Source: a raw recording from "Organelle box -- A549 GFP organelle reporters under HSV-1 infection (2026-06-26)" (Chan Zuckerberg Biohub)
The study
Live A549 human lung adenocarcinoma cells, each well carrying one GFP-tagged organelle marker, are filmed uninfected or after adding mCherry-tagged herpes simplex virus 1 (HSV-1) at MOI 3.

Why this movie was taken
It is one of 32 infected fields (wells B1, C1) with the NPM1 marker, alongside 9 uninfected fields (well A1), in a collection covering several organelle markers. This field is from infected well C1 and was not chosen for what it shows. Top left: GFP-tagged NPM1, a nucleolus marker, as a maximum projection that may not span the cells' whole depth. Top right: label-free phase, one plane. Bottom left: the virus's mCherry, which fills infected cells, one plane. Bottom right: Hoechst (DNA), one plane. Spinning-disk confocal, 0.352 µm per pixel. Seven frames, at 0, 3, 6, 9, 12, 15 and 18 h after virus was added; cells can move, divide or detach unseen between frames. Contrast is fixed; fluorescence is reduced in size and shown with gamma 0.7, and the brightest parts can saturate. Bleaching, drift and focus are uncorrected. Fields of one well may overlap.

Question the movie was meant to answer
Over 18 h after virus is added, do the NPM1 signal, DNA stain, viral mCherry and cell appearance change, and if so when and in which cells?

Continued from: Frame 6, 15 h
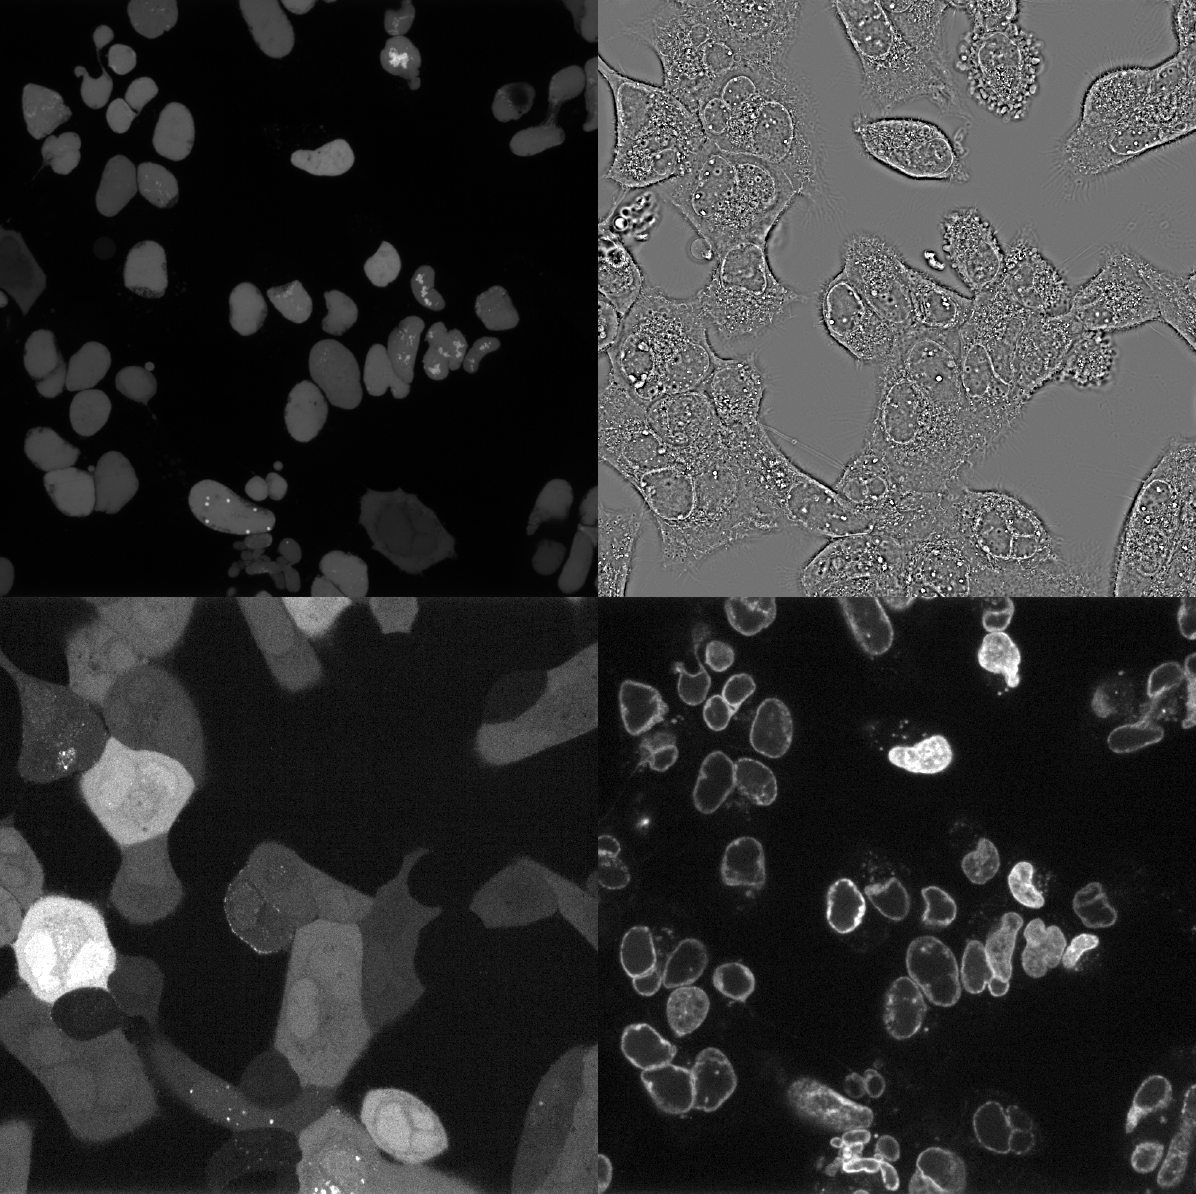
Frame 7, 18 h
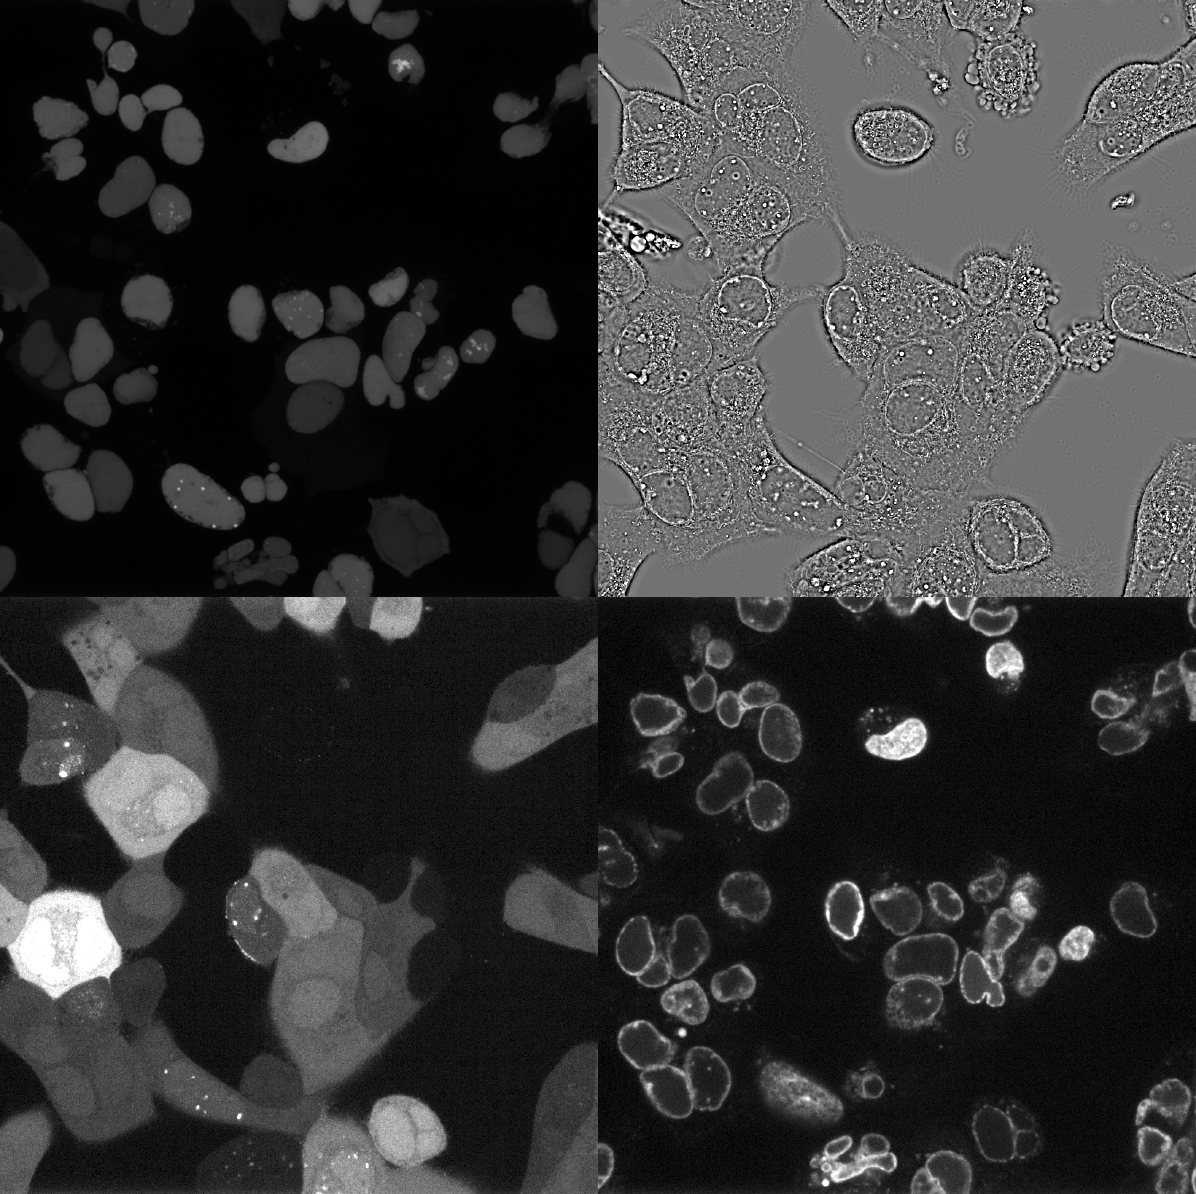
Loss of nuclear NPM1 confinement is spreading, and it still does not require the cell to come apart. In the brightest mCherry cell, apparently binucleate, the nucleus that became hollow first has lost more than half its NPM1 and faint NPM1 fills the cytoplasm, while its partner stays bright. The same happens in the binucleate cell whose two nuclei remodelled at different times: the nucleus that led has now dimmed by more than half, with a faint cytoplasmic haze, and its sister is unchanged. NPM1 loss therefore seems to follow each nucleus's own progress, which argues against a cell-wide switch alone. A simple hole in one envelope is not favoured either, because in the second cell the dimmed nucleus remains richer in mCherry than its sister and the cytoplasm; selective transport, or mCherry held by binding, could explain that. Two mCherry-positive cells cut off by the field's edge also show newly diffuse NPM1. The first cell to lose NPM1 at 15 h is still attached and retains mCherry.

Nuclear takeover also continues in late cells: in the central cluster, one nucleus has exchanged its nucleolar fragments for smooth NPM1 as its chromatin became more rim-like. The large nucleus still keeps its NPM1 foci and mottled chromatin although its mCherry has kept rising, so its chromatin change lags viral gene expression. A few contracted or blebbed mCherry-negative cells keep distinct nucleoli. By 18 h most infected cells are nucleolus-poor yet attached, so nucleolar dispersal precedes lysis.

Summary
NPM1 exchanges continually between nucleolus and nucleoplasm, so its pattern reports nucleolar organisation. At 0 h, NPM1 marked compact nucleoli and chromatin filled the nuclei. From 3 h, before any mCherry, some nucleoli loosened, and this progressed at every later time; nucleoli in uninfected fields stayed compact to 18 h. By 6 h a handful of cells had faint mCherry, several with chromatin reduced to a rim. This fits HSV-1 replication compartments filling the nuclear interior, although viral DNA and proteins there were not labelled. From 9 to 15 h mCherry brightened and spread asynchronously, and NPM1 became smooth as chromatin retreated, sometimes through an intermediate stage of small foci. At 15–18 h several infected cells also had NPM1 in the cytoplasm, one faintly from 12 h. From 6 h the sheet opened gaps, reaching about a quarter of the field, while gaps in uninfected fields closed. Some contracted or blebbed cells were mCherry-negative with intact nucleoli. Most infected cells stayed attached, so nuclear takeover generally preceded visible lysis.

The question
Largely answered: all four readouts change, and three uninfected fields show none of these changes. mCherry is absent at 0 and 3 h, then marks roughly 8, 33, 70, 85 and 91% of measured nuclei at 6, 9, 12, 15 and 18 h. Nuclei with nearly even NPM1 rise from 2% to about 86%, beginning at 3 h, against 8% or less without virus, so bleaching is not the main cause. Chromatin rims become convincing from 6 h, sometimes before detectable mCherry. Order varies: many nuclei lose nucleolar contrast before showing a rim or mCherry, while in others the rim comes first. Redistribution of NPM1 (B23) is known in HSV-1 infection and involves the viral protein UL24 (PMC3019417), which is not tested here. The match is imperfect: the compact, Hoechst-bright cell has smooth NPM1 without clear mCherry or a chromatin rim. Gap opening is associated with infection across fields, but contraction of a single cell does not track its mCherry. Three-hour gaps, single-plane Hoechst and one uninfected well limit timing and cause.

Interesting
1. In two binucleate cells, the nucleus that remodelled first is the one that loses NPM1 to the cytoplasm by 18 h, while its partner keeps it. Where unsaturated, mCherry stays richer in the losing nucleus. Nuclear-autonomous, selective NPM1 release is my guess; impaired pores, known in HSV-1 infection (PMC6584977), are an alternative if mCherry is bound. Confidence is moderate for the order, low for the mechanism. Test: an inert nuclear reporter, lamin imaging and FRAP.

2. The large nucleus keeps small NPM1 foci and mottled chromatin from 12 to 18 h, although its mCherry rises about fourfold. Viral expression is therefore not stalled, and at 15 and 18 h its bright mCherry puncta lie microns from the NPM1 foci, so the reporter is not gathering at those remnants. Chromatin displacement may be uncoupled from expression here. Test: z-stacks with ICP8 and fibrillarin staining.

3. A binucleate cell's nuclei remodelled at different times (9 h), converged by 12 h, then differed again at 18 h. Genome arrival or activation may differ per nucleus, with shared viral proteins only partly equalising them. Confidence is moderate. Test: labelled viral genomes with frequent imaging of binucleate cells.

